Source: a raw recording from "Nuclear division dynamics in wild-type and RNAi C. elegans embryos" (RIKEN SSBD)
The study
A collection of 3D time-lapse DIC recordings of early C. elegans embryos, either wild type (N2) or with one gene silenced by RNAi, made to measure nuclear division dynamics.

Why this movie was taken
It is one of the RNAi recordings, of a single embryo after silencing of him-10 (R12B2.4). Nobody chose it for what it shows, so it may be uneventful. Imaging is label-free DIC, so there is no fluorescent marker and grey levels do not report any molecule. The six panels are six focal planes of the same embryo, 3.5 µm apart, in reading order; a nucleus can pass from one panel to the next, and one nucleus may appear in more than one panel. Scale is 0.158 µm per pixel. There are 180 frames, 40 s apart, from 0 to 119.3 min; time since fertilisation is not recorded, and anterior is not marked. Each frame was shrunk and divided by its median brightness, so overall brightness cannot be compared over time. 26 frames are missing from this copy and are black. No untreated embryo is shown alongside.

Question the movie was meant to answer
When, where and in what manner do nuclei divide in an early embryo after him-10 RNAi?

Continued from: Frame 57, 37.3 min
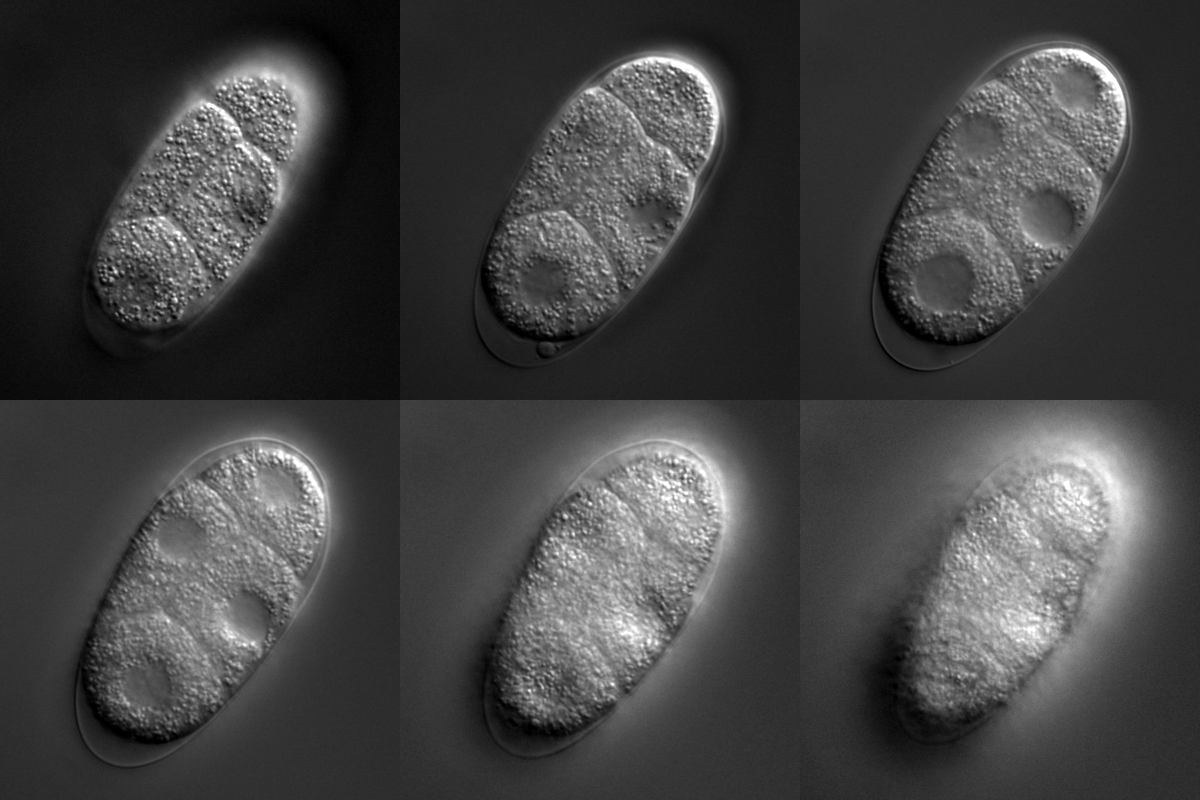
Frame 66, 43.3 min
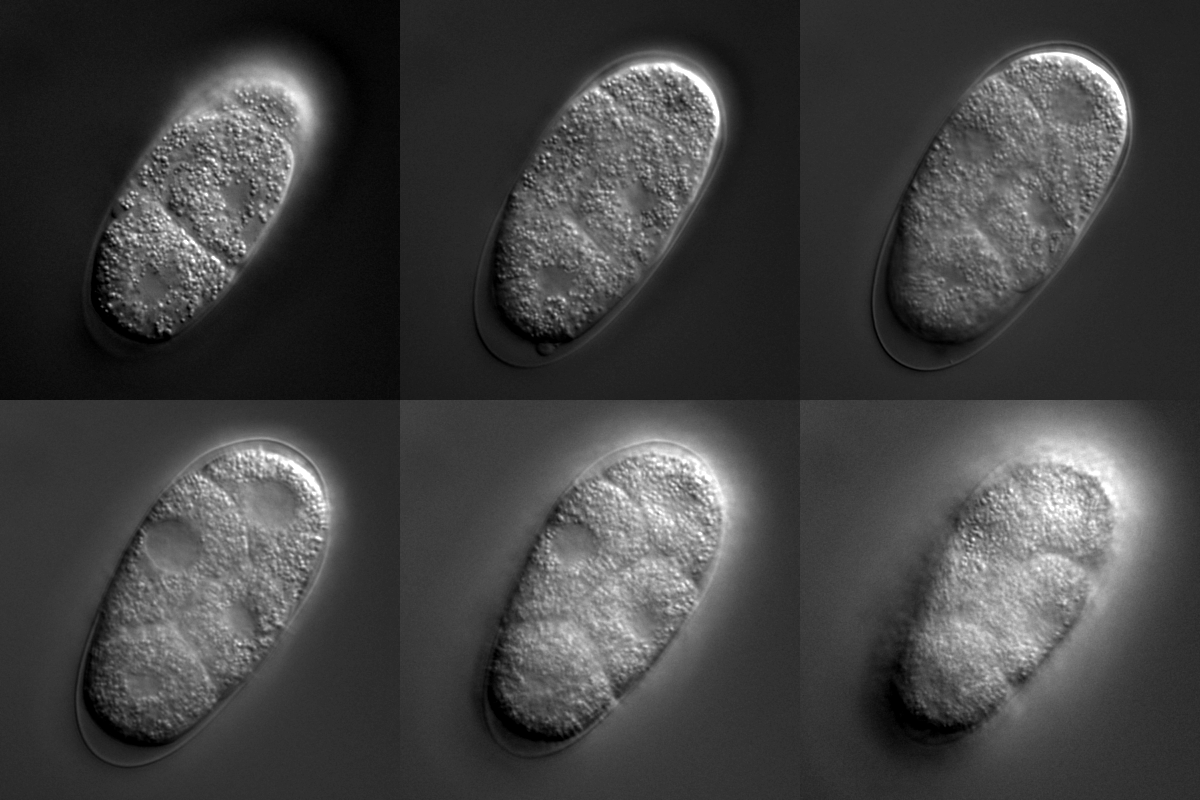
ABa and ABp enter mitosis nearly together and are probably now in anaphase, while EMS and P2 stay in interphase. The AB-daughter nuclei shrink and lose their sharp outlines between 40.0 and 41.3 min, probably marking envelope breakdown. By 43.3 min the middle planes have lost both discs. Yolk-poor patches now lie in shallow planes of both cells, with a fainter, rounded region deeper in ABp, so the spindles probably run largely through the focal stack. That fits the roughly left-right divisions known in wild type. The patches could be asters or separating chromosome masses, and neither furrow can be judged complete from this viewpoint.

ABp broadens across the shallow surface over EMS, and curved cell borders sharpen in deeper planes, consistent with both cells elongating through the depth. EMS and P2 keep intact, enlarging nuclei, and both shift slightly deeper, perhaps pushed by their neighbours.

Breakdown to apparent pole separation takes only about 2-3 min, so there is again no long arrest. Segregation along the depth axis is hard to assess here.

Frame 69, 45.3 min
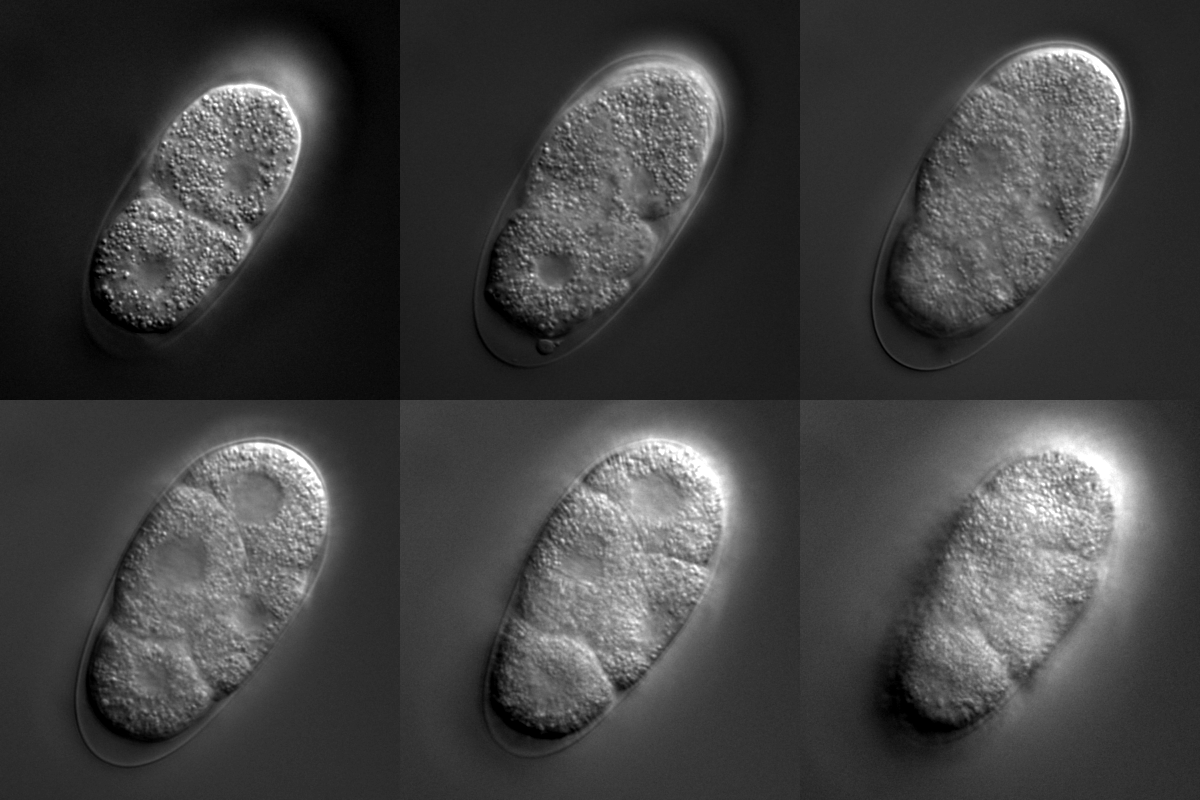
The AB daughters are probably finishing division through the depth of the embryo, while EMS moves toward its own mitosis. In the shallowest planes, one large ABa-derived and one large ABp-derived cell round up, with the cleft between them deepening from 44.0 to 45.3 min. Deeper down, rounded profiles with sharper curved borders lie beneath them, probably the sister cells. Cortical contraction during cytokinesis would explain this rounding. The cleavage membranes run nearly parallel to the focal planes, so their completion is unproven. The shallow ABa-side patch becomes compact and better defined, probably a re-forming nucleus. Patches in the deeper sisters stay too faint to judge segregation.

The shallow ABp-derived cell slides posteriorly and replaces P2 in the top plane, while P2's nucleus becomes clearer deeper, supporting displacement by neighbours. EMS's nucleus moves from its outer flank toward the cell centre and loses its crisp edge by 45.3 min, possibly late prophase or early envelope breakdown. P2's nucleus stays intact, consistent with EMS preceding P2.

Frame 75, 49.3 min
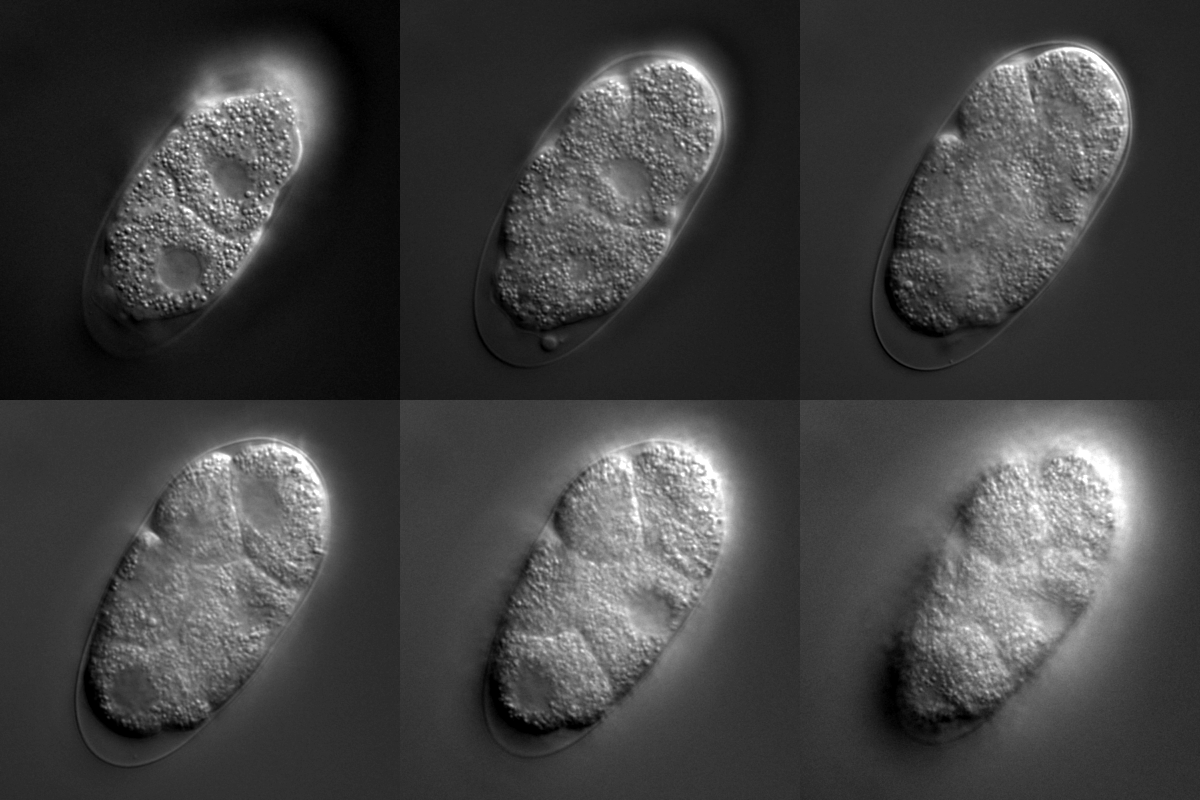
EMS divides along the embryo's length, giving a seven-cell embryo, while the AB granddaughters rebuild their nuclei. EMS's nucleus fades from its central position by 46.7 min, and a yolk-poor, probably spindle, region stretches through the cell by 47.3 min. By 48.7 min a curved boundary cuts off a posterior cell against P2 (presumed E) from a more anterior one (presumed MS), and by 49.3 min a notch marks the furrow at the outer flank. In other work, Wnt/MOM-2 and SRC-1 signalling from P2 orients this spindle and helps specify E. Cleavage again follows nuclear fading by only about 2-3 min.

Each of the four presumed AB granddaughters now shows one nucleus: two enlarging near the shallow surface and two deeper. This supports the inferred divisions through depth and argues against gross missegregation, though small chromosome losses remain undetectable. The anterior cell edge ruffles briefly, probably through cortical contractility as neighbours rearrange.

MS and E show no clear nuclei yet. P2's nuclear outline softens by 49.3 min, possibly late prophase, preserving the EMS-before-P2 order.

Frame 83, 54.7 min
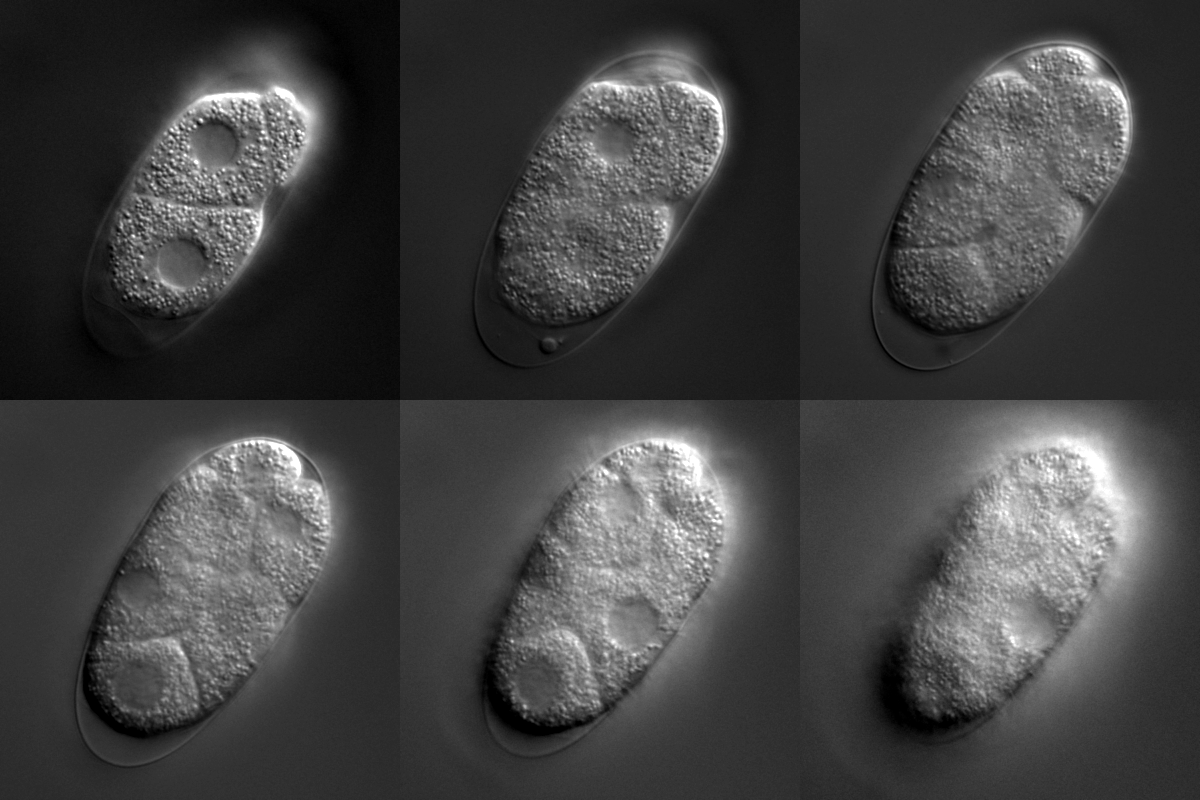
P2 divides, bringing the embryo to its expected eight cells, and the AB granddaughters grow their nuclei for another round. P2's fading nuclear area is followed by a notch at the posterior end by 51.3 min. The notch deepens by 52.0 min, and by 54.7 min a small cell caps the tip (presumed P3) beside a larger one (presumed C) on the ABp side. The unequal split fits the germline lineage's polarised divisions. P2 furrows about 2-3 min after EMS and about 2 min after its nucleus softened, again without a long arrest.

E and MS rebuild nuclei, E's distinct by 52.0 min and MS's visible near the outer flank by 54.7 min. Their flank notch disappears, probably as adhesion spreads the cells together after cytokinesis. C appears to push into the shallowest plane beside the ABp descendant.

All four AB nuclei are large, smooth and single, and C has a fainter nucleus. P3's remains unclear, so its chromosome inheritance cannot be judged. Gross missegregation is still not evident.

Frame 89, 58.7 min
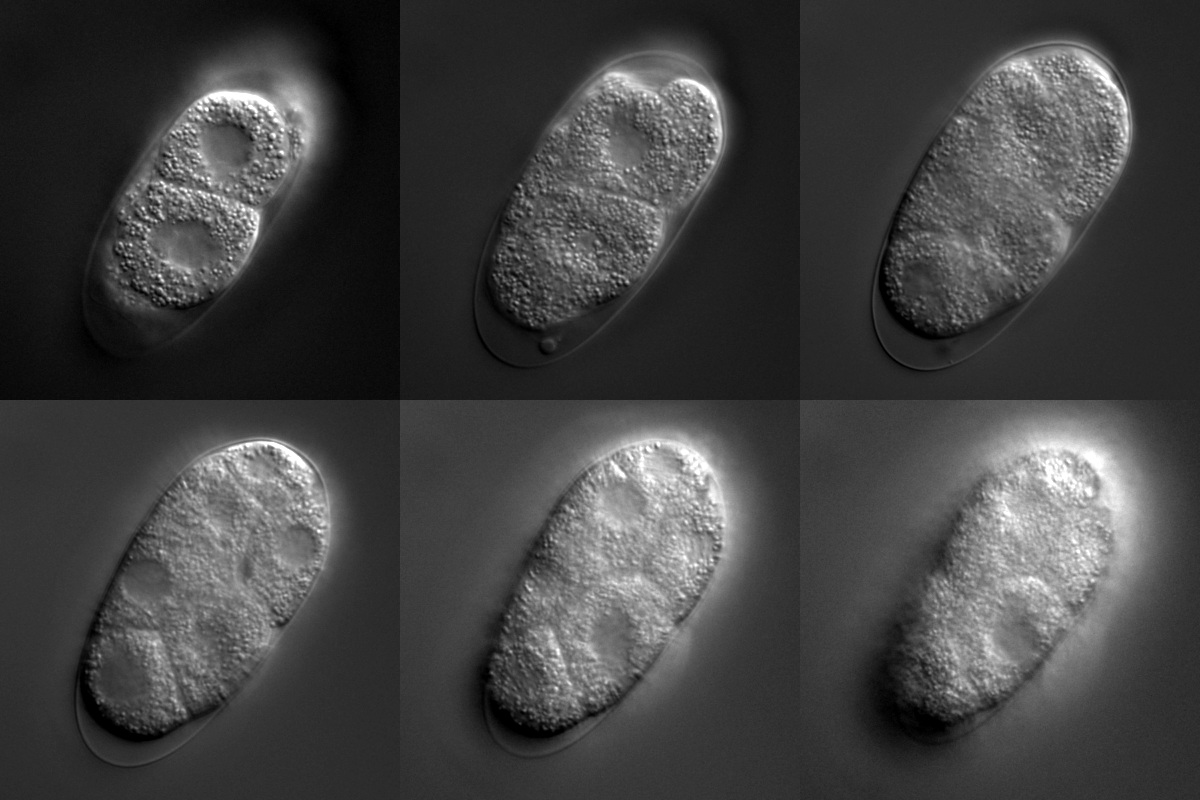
The four AB granddaughters are approaching or entering their next mitosis, while the P1 descendants remain in interphase. By 58.7 min the two shallow AB nuclei have softer, less even outlines, and their cells round up with a deeper cleft between them. The deep ABp-derived cell also gains a sharp, curved border around a broad, diffuse nuclear area. This fits late prophase, when chromosomes condense and cortical tension rises, but envelope breakdown is not certain and no spindle or furrow is visible. The deep ABa-derived nucleus shifts toward shallower planes, perhaps through cell rearrangement or centrosomal positioning.

C withdraws from the shallowest plane, reversing its earlier rise, as the rounding ABp-derived cell stays on top. The notch between P3 and C largely smooths out in the middle planes, probably through adhesion after cytokinesis.

MS, E and C each show one nucleus, and a small clear area in the presumed P3 is now probably its nucleus. Gross missegregation in P2's division therefore looks unlikely, although small chromosome losses would stay hidden.

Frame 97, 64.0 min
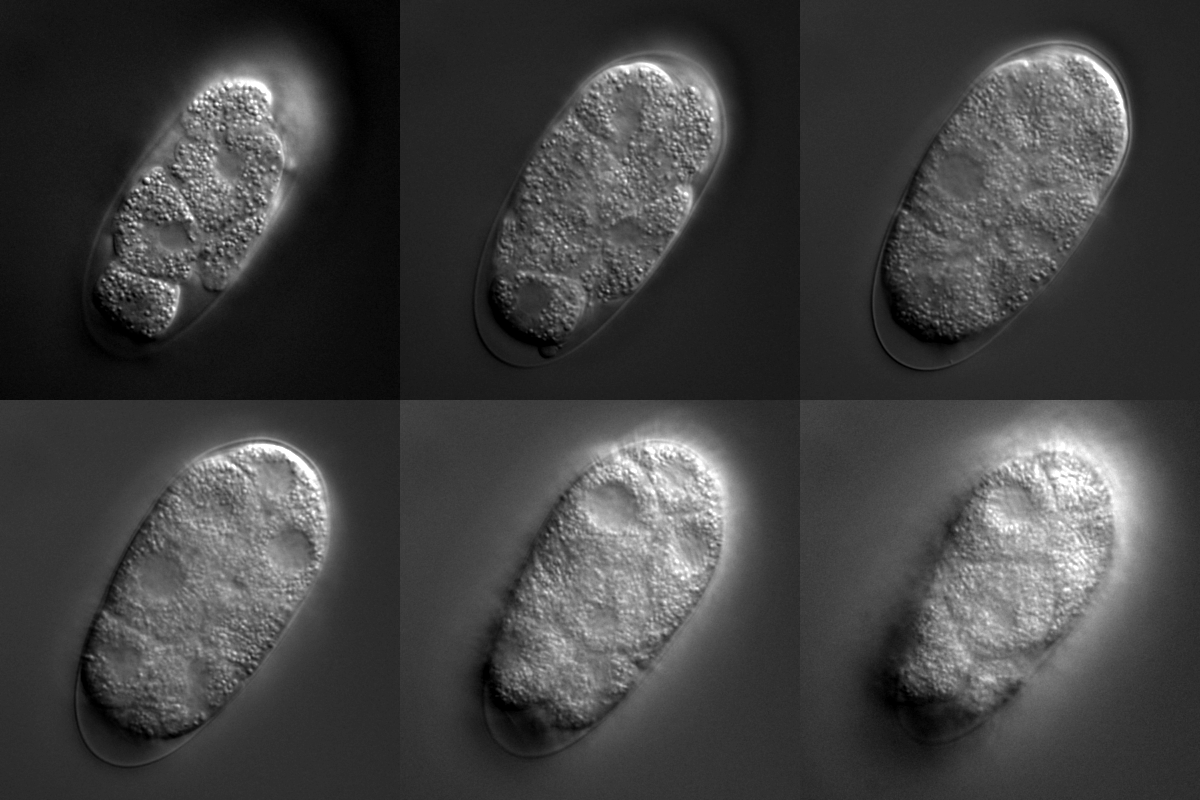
The AB granddaughters carry out their next mitosis, taking the embryo toward the 12-cell stage, while the P1 descendants stay in interphase. In the two shallow cells, the nuclear areas lose their outlines by 60.6 min and lengthen into yolk-poor, probably spindle, regions: across the embryo in the ABa-derived cell and more lengthwise in the ABp-derived one by 61.3 min. By 64.0 min smaller cells with re-forming nuclei replace them.

The deep ABa-derived cell probably divides through depth. A small cell emerges at the anterior tip in the shallow planes by 61.3 min and holds one clear nucleus by 64.0 min. The deep ABp-derived nucleus fades by 60.6 min, but its daughters remain hard to resolve.

MS, E, C and P3 keep their nuclei, MS's moving inward and slightly shallower, so the lineages remain offset in timing. Division within minutes again argues against a long arrest. The clear daughter nuclei look single, but missing frames hide late anaphase, and bridges or small chromosome losses could escape notice.

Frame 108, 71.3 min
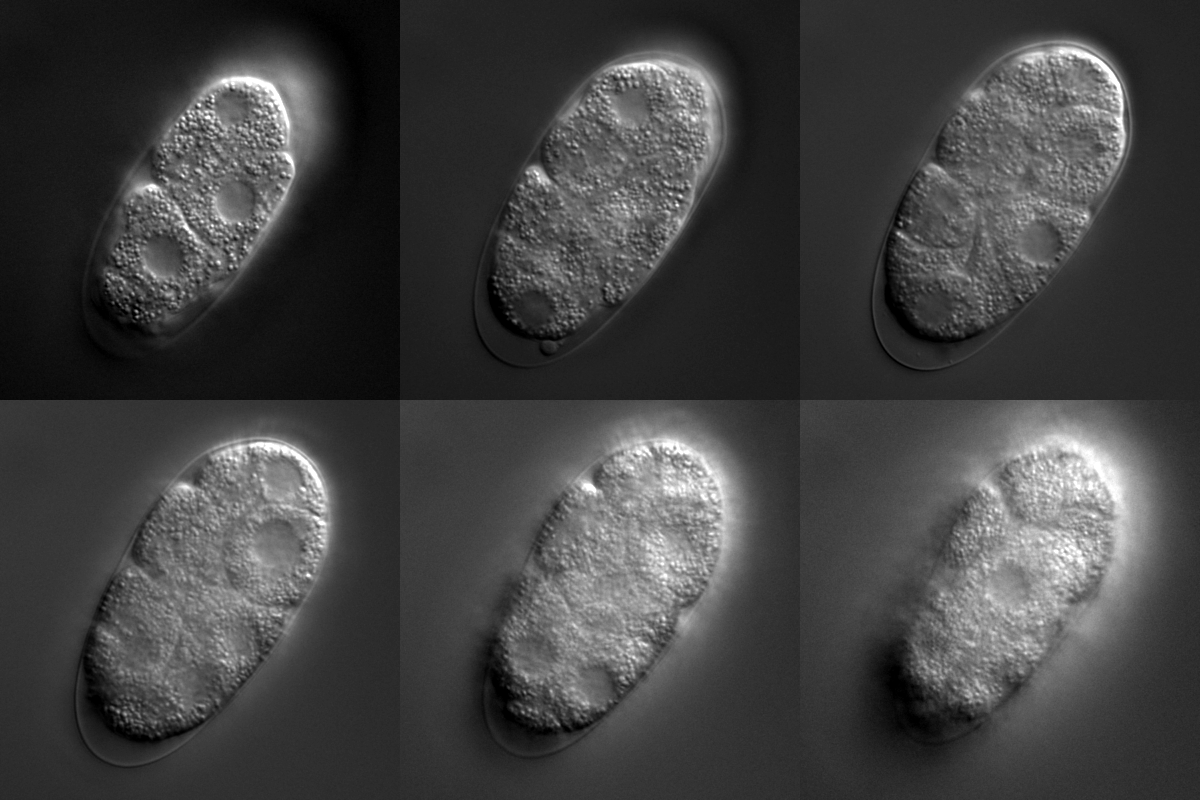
MS and E, the presumed endomesodermal sisters, go through mitosis while the AB descendants are in interphase, taking the embryo from about 12 cells toward 14. Their round nuclei are still clear at 66.6 min but gone by 70.0 min, leaving diffuse yolk-poor areas. By 71.3 min notches indent the flank close to where each nucleus lay, and curved borders separate rounded cells, most convincingly around E in the deepest planes. These are probably cleavage furrows, though some of the MS notch may be an AB cell border. Cleavage within five minutes of an intact nucleus again argues against a long arrest, but missing frames hide metaphase and early anaphase.

The AB nuclei enlarge and sharpen. Probably eight single nuclei can be traced across the planes, including deep ones previously unresolved, so gross missegregation in that round looks unlikely. The anterior-tip cell flattens into its neighbours, as expected when cortical tension falls after cytokinesis.

C's nucleus grows large with a crisp outline and P3's stays intact, so both lag behind MS and E. The new MS and E daughters' nuclei cannot yet be judged.

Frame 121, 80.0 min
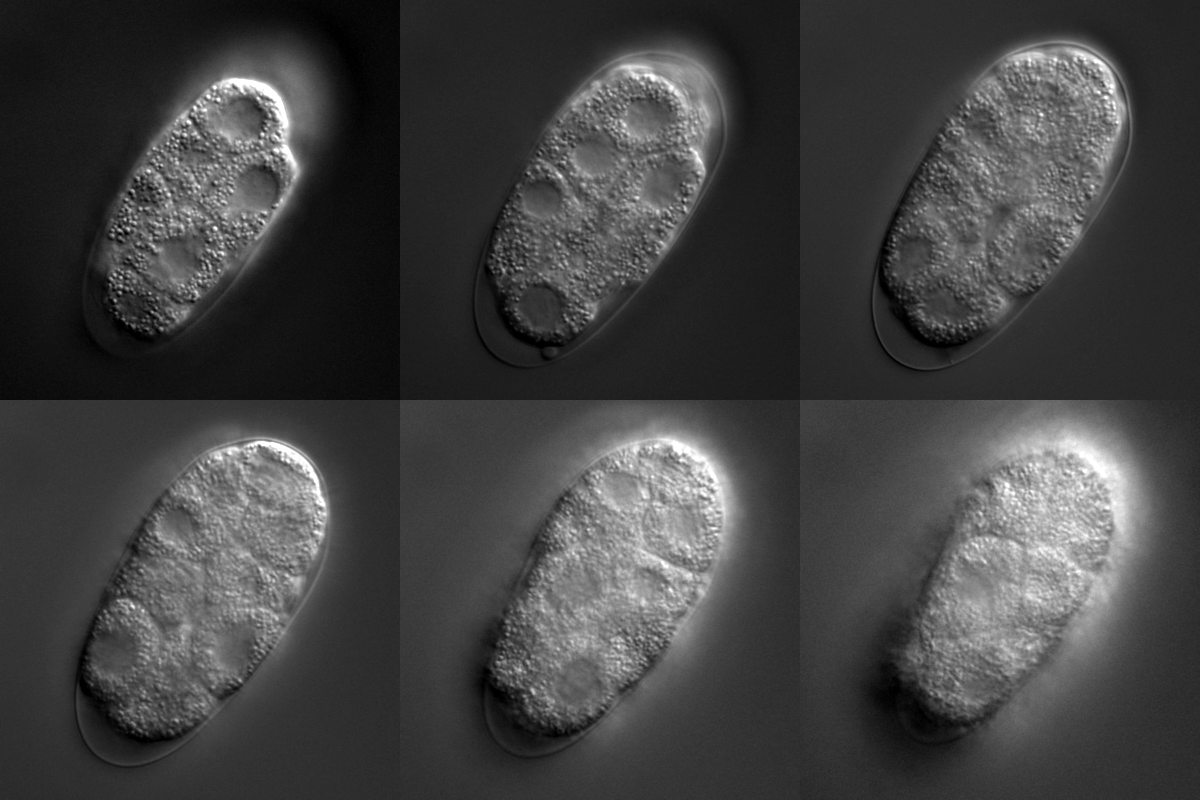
C divides, bringing the embryo to about 15 cells; P3 then appears to enter mitosis, alongside the eight AB descendants. C's large nucleus is intact at 72.6 min. By 74.6 min a spread-out yolk-poor area has replaced it, the flank indents by 75.3 min, and by 76.0 min a deep cleft separates two rounded cells, so cleavage again follows an intact nucleus by only about 3 min. Two missing frames hide envelope breakdown, but not the later spindle region. One daughter already holds a small nucleus at 77.3 min.

P3's nucleus stays round to about 78.0 min and loses its outline between 78.6 and 80.0 min, roughly 5 min after C's. This keeps the germline cell behind its somatic sister, as expected for these unequal sisters.

The presumed MS and E daughters re-form compact nuclei by 76.0-77.3 min, and their flank notches disappear. This supports the earlier cleavages and argues against gross missegregation, though small losses remain hidden.

AB nuclei enlarge, then several soften between 78.6 and 80.0 min as their cells round up, fitting late prophase or envelope breakdown with rising cortical tension. Their broad synchrony persists, but no AB spindle or furrow is clear yet.

